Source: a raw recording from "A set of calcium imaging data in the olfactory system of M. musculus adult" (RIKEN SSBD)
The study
In vivo two-photon GCaMP imaging of the adult mouse olfactory system (sensory neuron cell bodies, their axon terminals in olfactory bulb glomeruli, and mitral/tufted cells), comparing activity during nasal airflow and during odors at several dilutions.

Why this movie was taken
It is one of several repeat trials at airflow rates 100, 200 and 300 (probably mL/min) in the same field, posterior3; this is rate 200, trial 4. It films olfactory sensory neuron axon terminals in glomeruli; the GCaMP variant is not recorded. Both panels show the same 509 x 509 µm field (1.99 µm per pixel). Left: fluorescence in gray, fixed contrast. Right: dF/F against the mean of 0-9 s: black no change, red +12%, yellow +32%, white +60% or more, blue -10%, cyan -20%. There are 104 frames, 0.429 s apart, from 0.0 to 44.2 s, as a 3-frame running mean. Stimulus times are not recorded; onset near 13 s is only inferred from sampled trials of the series, and the end is unknown. There is no breathing trace and no motion or bleaching correction. Sniffs cannot be resolved; fast flicker or banding may be aliasing.

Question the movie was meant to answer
Does calcium in sensory axon terminals change during nasal airflow without a named odor, and if so where and when?

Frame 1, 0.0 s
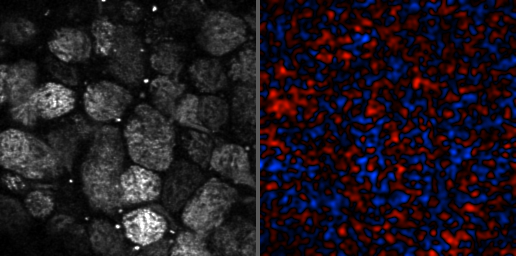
Each rounded territory here is a glomerulus, a ball of neuropil where olfactory sensory axons end on mitral, tufted and periglomerular dendrites. From other work, the axons entering one glomerulus come from neurons expressing the same odorant receptor, so each glomerulus reports the pooled input of one receptor type. Spikes arriving from the nose open presynaptic calcium channels. GCaMP in the terminals brightens as calcium rises, before and during glutamate release, while local GABA and dopamine can restrain that entry. Many sensory neurons also respond to air pressure, probably through the same cAMP cascade that odors use, so the trial asks which glomeruli airflow alone can recruit. Trace odorants in the air stream remain an alternative drive.

The terminals are now at rest. About thirty glomeruli, mostly 60 to 120 µm across, stand out against dark gaps where unlabelled juxtaglomerular cells probably sit, and streaks beside a few look like incoming axon bundles. Their unequal brightness reflects GCaMP level, axon density, depth and resting calcium together, so it does not rank activity. Relative to baseline, increases and decreases are finely intermixed and mostly ignore glomerular borders, as noise would. One loose cluster of small increases near the left-hand glomeruli could be spontaneous or breathing-driven input, or chance.

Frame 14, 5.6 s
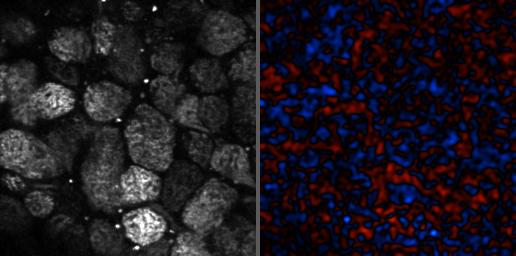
The terminals stay at rest through 5.6 s, and no glomerulus fills in as a unit, as it would if the axons of one receptor type fired together. The small rise near the left-hand glomeruli is weaker by 0.9 s and gone by 2.6 s, so it was a brief fluctuation or chance and not sustained input.

Slight decreases spread across much of the field around 3.9 to 4.7 s, and weak increases then gather among the lower glomeruli. These shifts stay near 10% and cross glomerular borders and the gaps between them. Shared breathing-driven input could move many glomeruli together, but slight tissue motion or breathing sampled too slowly would give similar bands, so I would not call them calcium events.

Rest here does not mean silence. In other work these neurons fire spontaneously and with breathing, and because this period supplies the baseline, any steady calcium entry is hidden in it.

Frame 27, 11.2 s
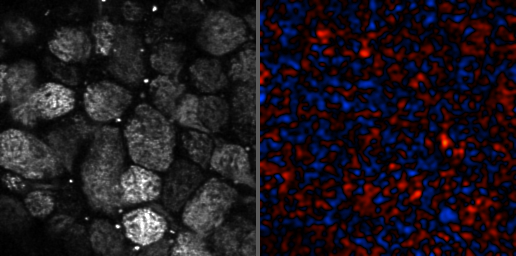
The sensory terminals remain at rest, and by 11.2 s no glomerulus has risen across its whole territory, so no receptor type's pooled input has detectably changed. Weak decreases spread over the upper and lower parts of the field at 8.6 s, then weak increases are more common at 10.3 s, and the mixture returns by 11.2 s. Such swings again ignore glomerular borders, which leaves shared breathing-driven input, sampled too slowly, and slight tissue motion as open explanations.

One small rise beside a small right-hand glomerulus appears at 10.3 s and is stronger at 11.2 s. It covers only a patch at the dim rim, with a decrease close by at 9.4 and 10.3 s. A shifting edge or noise over dim tissue fits better than the axons firing together, though a few local terminals cannot be excluded.

The last two seconds fall outside the baseline period, yet the terminals stay near it, so resting calcium shows no obvious slow drift before the inferred airflow onset.

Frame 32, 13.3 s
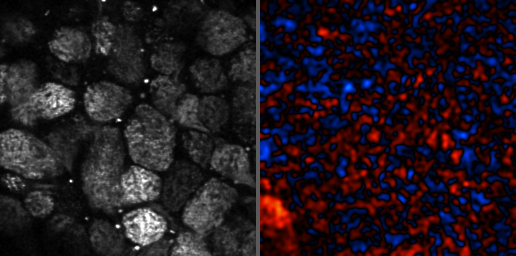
Sensory axons in one glomerulus have begun to respond. By 13.3 s a dim glomerulus cut off by the left edge, near the lower corner, rises over most of its visible territory, by about 11% on average and locally above 15%, having shown no such rise at 12.9 s. This is the first change to fill a glomerulus as a unit, as expected when axons sharing one receptor type fire together and open presynaptic calcium channels. Its low resting fluorescence did not predict this. The timing fits the inferred airflow onset, so pressure-sensitive cilia or a trace odorant could be the drive; one rise cannot separate them, and the running mean blurs its exact start.

One glomerulus at the lower edge may be starting too, with a coherent rise of about 5 to 8%. The others stay near baseline, so recruitment is selective so far.

The small rise at the right-hand glomerulus's rim persists, strongest near 12.0 s and then weaker. That persistence makes pure noise less likely, but its small extent still favours an edge shift over pooled input.

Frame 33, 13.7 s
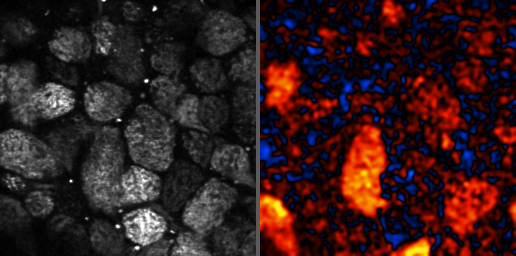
Sensory axons of several receptor types now respond almost together, as expected if one stimulus reached the nose and opened presynaptic calcium channels in many terminals. By 13.7 s the long central glomerulus has risen from baseline to nearly 20% along its whole length. A glomerulus cut off by the lower edge reaches about 25%, and one near the upper left about 14%. The large lower-right glomerulus and the top one rise about 10%, and a patch of small glomeruli to the right of centre 6 to 7%.

The lower-left glomerulus has climbed to about 22% and led by about one frame, perhaps through higher sensitivity or earlier airflow exposure of its neurons. A separate glomerulus just below it now rises too, by about 11%.

Recruitment stays selective: the bright glomerulus touching the long one remains near baseline, with a sharp boundary between them. Rises that fill glomeruli and stop at their borders argue against tissue motion. Pressure sensing and trace odorants both remain possible drives.

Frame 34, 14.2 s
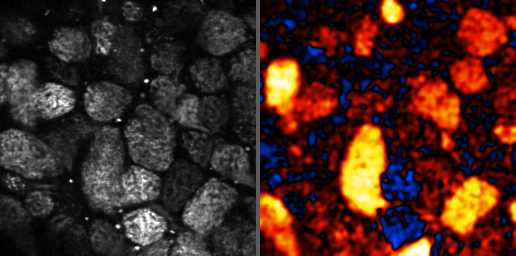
Sensory axons of more receptor types are being recruited, and calcium in those already active is climbing steeply. Between 13.7 and 14.2 s the long central glomerulus reaches about 37%, the upper-left one about 40%, the one at the lower edge nearly 50%, and the lower-right one about 30%. The small top glomerulus jumps to nearly 40%, and the upper-right pair and two adjoining glomeruli right of centre fill in at roughly 13 to 19%. Two more join: a small, bright upper glomerulus at about 13% and the bright one beside the upper-left responder at about 10%. The lower-left glomerulus, first to rise, has nearly levelled off near 26%. Uncorrected detector offset shrinks percentage changes most in dim glomeruli such as this one, so its size cannot be ranked against the others.

Two bright glomeruli, the one touching the long glomerulus and the one below it, begin to dip by about 3 to 4% across most of their territories. Ongoing firing may have fallen, or GABA and dopamine from neighbouring circuits may be restraining calcium entry; a slight focal shift is also possible. The large glomerulus on the long one's other upper flank stays near baseline, so recruitment remains selective.

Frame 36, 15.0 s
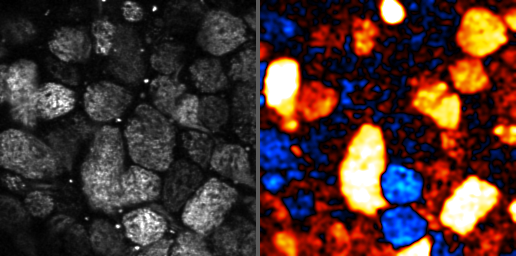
Sensory axons are now splitting into three groups: terminals still gaining calcium, terminals losing it, and one early responder already falling. The upper-left and small top glomeruli exceed the 60% display limit over most of their territories, perhaps reaching about 80 and 100%, and the lower-right one climbs from about 30% to nearly 60%. The long glomerulus gains most by 14.6 s and then slows just above 50%, so calcium entry there may be approaching balance with clearance. The upper-right and right-of-centre glomeruli reach about 20 to 40%, and the small, bright upper one about 20%.

The lower-left glomerulus, first to respond, drops to roughly 5 to 10%, so its levelling was the start of a decline, perhaps through adaptation in the nose or presynaptic inhibition. The separate glomerulus just below it holds near 20%, so the decline is specific to one set of axons.

The two dips deepen to about 10 to 15%, and similar but weaker decreases now emerge in the large left-hand glomerulus and two small ones, one below it and one at the upper left edge. Their steady growth and sharp borders make a focal shift less likely. Reduced ongoing firing remains a candidate, as does inhibition: in other work GABA-B receptors on these terminals are tonically engaged by GABA spilling over from periglomerular cells (PMC13223235).

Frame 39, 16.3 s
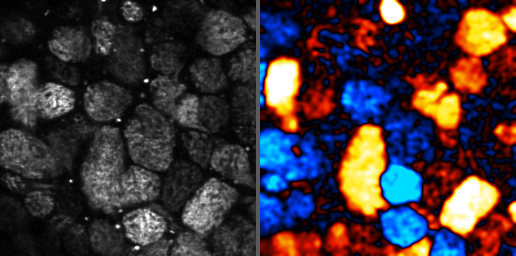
Falling calcium now dominates the sensory terminals, as decreases spread to more glomeruli and several responders pass their peak. The glomerulus touching the long one dips steadily to about 20% below baseline, and the large left-hand one to about 10 to 17%. The round glomerulus above the long one joins as a unit by 15.9 s, and one near the lower edge follows. Drops this large suggest that these axons carried substantial resting calcium, probably from ongoing firing that is now reduced or restrained presynaptically. Their patchwork argues against bleaching, though a slight focal shift could add to the weaker dips.

The long glomerulus sinks to roughly 40%, so its slowing preceded a decline, not a lasting plateau, and the small, bright upper one halves from 20 to 10%. The first responder falls right through baseline to about 10% below it across its territory, only 2 s after its peak near 26%. Clearance alone would not explain that; suppression after excitation is likely. The glomerulus just below it stays raised by about 18%, so this switch too stops at a glomerular border. The upper-left, top and lower-right glomeruli stay near or above 60%, so their input persists longer.

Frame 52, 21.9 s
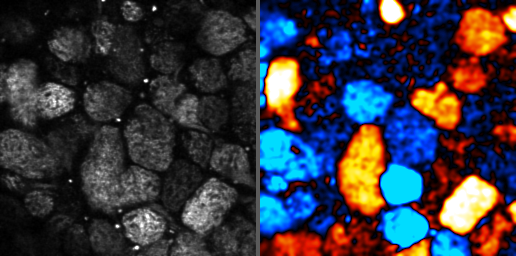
The sensory terminals have moved from rapid recruitment into a slow phase: excitation mostly weakens while suppression deepens. The long glomerulus eases from about 40% to nearly 30%, and the upper-right and right-of-centre glomeruli also decline gradually. The upper-left, top and lower-right glomeruli stay strongly elevated, though the upper-left one softens. A glomerulus cut off by the upper-right corner instead creeps up to nearly 50%, so decline is not universal. Calcium sustained for seconds suggests continuing input, with receptor adaptation or presynaptic inhibition probably trimming it where it falls.

The first responder completes its reversal, sinking from 10% to nearly 20% below baseline. The round glomerulus, the large left-hand one and the one beneath the deepest dip reach similar levels, and the deepest dip itself passes the display's 20% limit, to perhaps 30%. The large glomerulus on the long one's upper flank now shows a decrease of almost 10% throughout its territory.

Local GABA and dopamine could produce this suppression, as could reduced firing in the nose. Dilution of ambient odorants is a weaker candidate: in awake mice, clean air hardly changed resting glomerular calcium (PMC13116878). Bleaching fits poorly with neighbours that stay elevated. No abrupt, shared recovery marks an airflow end yet.

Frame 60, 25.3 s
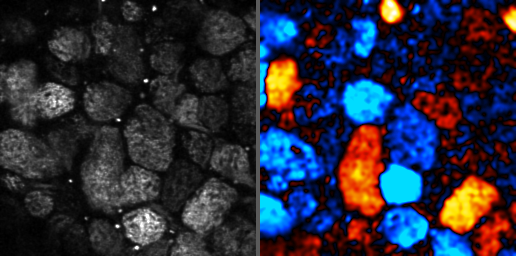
The sensory axons now lose excitation together, as expected if the airflow ended near 24 s, about 11 s after the inferred onset. The responders drift only slightly until 23.6 s, then drop within one to two seconds. The upper-right and right-of-centre glomeruli fall from roughly 12 to 25% to 6% or less, the long one to about 17%, the upper-left and lower-right ones to 25 to 30%, and the top one to near 43%. With less spiking from the nose, calcium entry slows and pumps and exchangers clear the terminals; GCaMP unbinding slows the visible decay.

Suppression does not lift in step. The large left-hand glomerulus and the one beneath the deepest dip recover partly, and raw fluorescence suggests the deepest dip has begun to lift although it remains beyond the 20% display limit. The round one above the long glomerulus and the first responder stay near 20% below baseline. Ongoing firing may resume slowly, or presynaptic inhibition may outlast the input.

One small, bright upper glomerulus sinks to roughly 15% below baseline from 24.0 s. Its axons had risen by about 20% near 15 s and drifted back to baseline by 21.9 s, so they respond in opposite directions at the two transitions. An offset response is likely, perhaps because airflow input had been balancing suppression that outlasts it.

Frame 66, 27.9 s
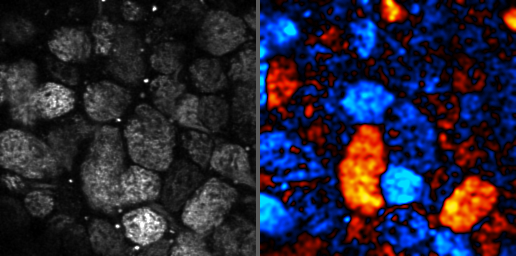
The sensory terminals are settling back toward baseline from both directions, as expected once the nose is no longer being driven. By about 26.6 s the upper-right and right-of-centre glomeruli have lost their excitation. The upper-left one falls to roughly 9%, and the lower-right and top ones to about 20%, more slowly than the initial drop near 24 s; clearance, GCaMP unbinding and residual firing could all contribute to this tail.

The long glomerulus breaks the pattern, edging up from about 17% at 25.3 s to 20%. Its terminals probably still receive input, perhaps ongoing firing released from presynaptic inhibition.

Suppression now lifts widely: the round glomerulus rises to about 13% below baseline, while the large left-hand one and the one beneath the deepest dip are nearer 5 to 8%. The deepest dip comes back within the display's range after 26.6 s, reaching about 17% below baseline. The first responder lags, still about 15% low, so recovery differs between receptor types. Recovery within seconds weakens bleaching as an explanation and fits returning tonic activity or waning inhibition.

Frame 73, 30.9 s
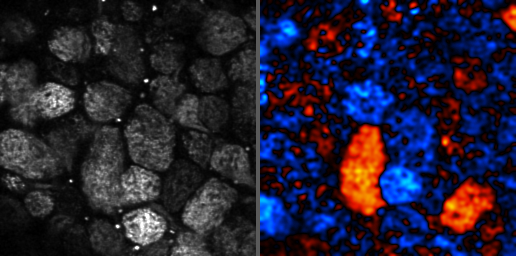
The sensory terminals continue to relax toward baseline, now slowly and at rates that differ between receptor types. The upper-left glomerulus loses its last coherent excitation by about 30 s and the small top one is nearly back by 30.9 s, while the lower-right one eases to about 14% and the glomerulus at the upper-right corner to about 16%. The long glomerulus barely declines, at about 18%. GCaMP unbinding alone should not hold a signal this long after the inferred airflow end, so its axons probably still fire above their earlier rate, or presynaptic inhibition on them has weakened.

Suppression keeps lifting: the deepest dip recovers to roughly 10 to 12% below baseline, the round glomerulus to about 8 to 9%, and the small upper one with the possible offset response becomes patchy. The first responder stays more than 10% low, supporting lasting suppression after excitation.

The small right-hand glomerulus that is the lower of the upper-right pair strengthens as a unit to about 7% near 29 to 30 s, then weakens to 4%, perhaps through spontaneous or breathing-driven firing.

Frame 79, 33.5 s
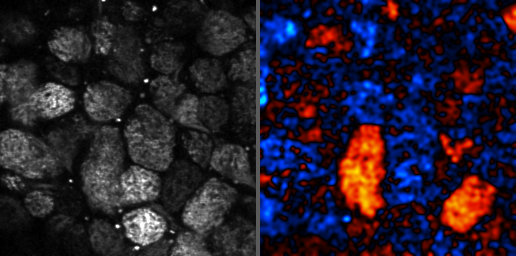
Suppression is now nearly gone from the sensory terminals, while a few receptor types keep elevated calcium. The deepest dip, beside the long glomerulus, recovers steadily from roughly 12% to about 5% below baseline and is patchy by 33.5 s. The round glomerulus and the first responder also recover to about 5 to 7% low, so the first responder's suppression was prolonged but reversible. Returning tonic firing or waning presynaptic inhibition would both fit.

The long glomerulus holds near 18%, and the lower-right one stops declining and edges from about 14 to 16%; the one at the upper-right corner still falls slowly, to about 13%. Calcium clearance and GCaMP unbinding should only lower these signals, so in the first two renewed or continuing input, or relief from inhibition, is more likely than a slow decay tail. Slow focal drift would have to favour these glomeruli selectively.

A small right-of-centre glomerulus shows a weak rise from about 31.8 s, but only over part of its territory, so pooled input from its axons is uncertain.

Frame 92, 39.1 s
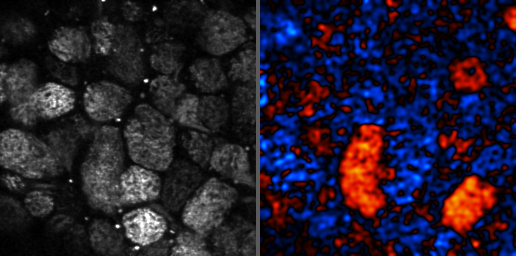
Most sensory terminals are now back near their pre-airflow calcium, while a few receptor types stay above it. Suppression clears further: the small upper glomerulus with the possible offset response loses its coherent dip by about 35 s, the round glomerulus becomes mostly patchy by 38 to 39 s, and the first responder reaches baseline. The deepest dip stalls near 4 to 5% low, a residue that bleaching or slight focal drift could explain as well as incomplete recovery.

The long glomerulus eases slowly from about 18% to 13%, while the lower-right one stays close to 15 or 16%. Some 15 s after the inferred airflow end, continued firing or weakened presynaptic inhibition still fits better than indicator decay.

The small right-hand glomerulus, the lower of the upper-right pair, strengthens again from about 37 s to near 7% over most of its territory. Such waxing and waning suggests fluctuating spontaneous or breathing-driven input, not an airflow response.

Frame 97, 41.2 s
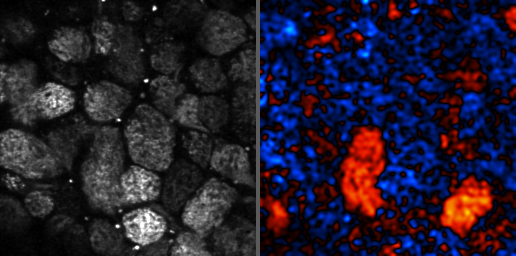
The sensory terminals stay near rest, and calcium in the few active receptor types changes little except in one. The first responder, at the left edge, passes above its pre-airflow level: a weak, patchy rise strengthens from about 39.9 s to about 7% on average, more over part of its territory, by 41.2 s. Its axons have thus gone from excitation through long suppression to slight elevation. This could be rebound as inhibition wanes or ordinary fluctuation in spontaneous or breathing-driven firing; nothing else suggests renewed airflow.

The long glomerulus stays near 12 to 13%, several points below its level before 37 s, so its extra input is probably fading slowly, while the lower-right one holds near 15 to 16%. The gap between them is small, so slow focal drift cannot be ruled out from their difference alone.

The small right-hand glomerulus loses its whole-territory rise, falling to 3 or 4% by 41.2 s, supporting waxing and waning input. The deepest dip remains near 5% low.

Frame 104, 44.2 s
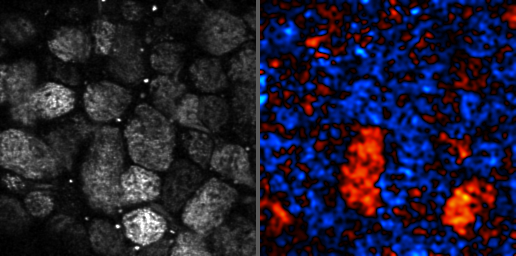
The sensory terminals end the trial close to rest, with calcium still raised in a few receptor types. The long glomerulus changes little, at about 11%, and the lower-right one eases from about 16% to 12%. About 20 s after the inferred airflow end, altered ongoing firing or inhibition remains likelier than indicator decay, though slow focal drift cannot be fully excluded.

The first responder gains nothing further, which weakens the idea of a growing rebound. The small right-of-centre glomerulus rises partially around 42.9 s, then shrinks, like spontaneous fluctuation. The round glomerulus dips weakly again, near 6%, which could be baseline wander.

Across this trial, calcium rose in selected receptor types and fell in others from about 13 s, and both changes mostly reversed after about 24 s. Without an odor-free control or stimulus record, pressure sensing and trace odorants cannot be separated.

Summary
Each glomerulus pools axons that, from other work, share one odorant receptor. Spikes from the nose open presynaptic calcium channels, and GCaMP reports the calcium that supports transmitter release. Until about 12.9 s no glomerulus changed as a unit. At 13.3 s one at the left edge, near the lower corner, rose, and by 13.7 to 14.2 s axons of several other receptor types had joined. The upper-left, top and lower-right glomeruli approached or exceeded 60%, while the long central one peaked just above 50% around 15 s, then declined. From 14.2 s other terminals lost calcium, several reaching the display's 20% limit and the deepest perhaps 30%, probably through reduced ongoing firing or presynaptic inhibition. The first responder switched from about 26% above baseline to nearly 20% below. Near 24 s, excitation dropped in many glomeruli together, as if airflow had ended. One small upper glomerulus, excited by about 20% near 15 s, now dipped about 15% below baseline. Suppression lifted more slowly, mostly by 33 to 39 s. The long and lower-right glomeruli were still raised by about 10 to 12% at 44.2 s.

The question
Mostly yes. Terminal calcium clearly changes without a named odor, and where and when are well shown: the 0.0 s frame has no glomerular pattern, 13.7 s shows selective recruitment, 21.9 s shows strong increases beside decreases of about 20% or more, and 30.9 s shows incomplete return. Responses that fill glomeruli, stop at their borders and differ in sign argue against motion or bleaching as the main cause. In two other trials at this rate, the same glomeruli change with the same signs from about 13.3 s and relax from about 24 s. Single trials at rates 100 and 300 share this timing and most signs. The changes are therefore locked to the trial's stimulus and not spontaneous. The long and lower-right glomeruli peak lowest in the trial at 100, as graded airflow input would predict, but one trial per rate is thin evidence. What in the air stream acts remains open: without a stimulus record, no-flow control or verified odor-free air, pressure sensing, trace odorants and changed breathing remain possible. Percentages understate dim glomeruli, because detector offset is not removed, so sizes should not be ranked between glomeruli.

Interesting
1. Terminals in touching glomeruli respond with opposite sign: the long one rises while its bright neighbour falls. The pattern is clear and repeats in all four other trials checked; the mechanism is not. Lateral presynaptic inhibition or lost tonic input could explain the fall. GABA-B receptors on these terminals are tonically engaged in other work (PMC13223235). Blocking GABA-B and D2 receptors locally, with filtered air and a calcium-insensitive reference, would separate these and check for focal shift.

2. The first responder is excited for about 2 s, then suppressed until the mid-to-late 30s. The switch repeats in both other trials at this rate and in the one at 300, but in the one at 100 the rise shrinks to near zero without clear suppression, so stronger flow may be needed. Adaptation in the nose or delayed inhibition could do this. The glomerulus just below stays raised during the airflow, so a mixed signal is unlikely, although the edge cuts the first responder off. More trials at each rate and imaging somata of the same receptor type would test where the switch arises.

3. The long and lower-right glomeruli stay raised about 20 s after the apparent end. They end about 10 to 16% up in all three trials at 200 and in the one at 300, but only 2 to 5% in the one at 100, which counts against random drift. Persistent firing or weakened inhibition could contribute; I am fairly sure of the elevation, less of its cause. Longer recordings, no-flow trials and naris closure after offset would test for continuing nasal input or drift.

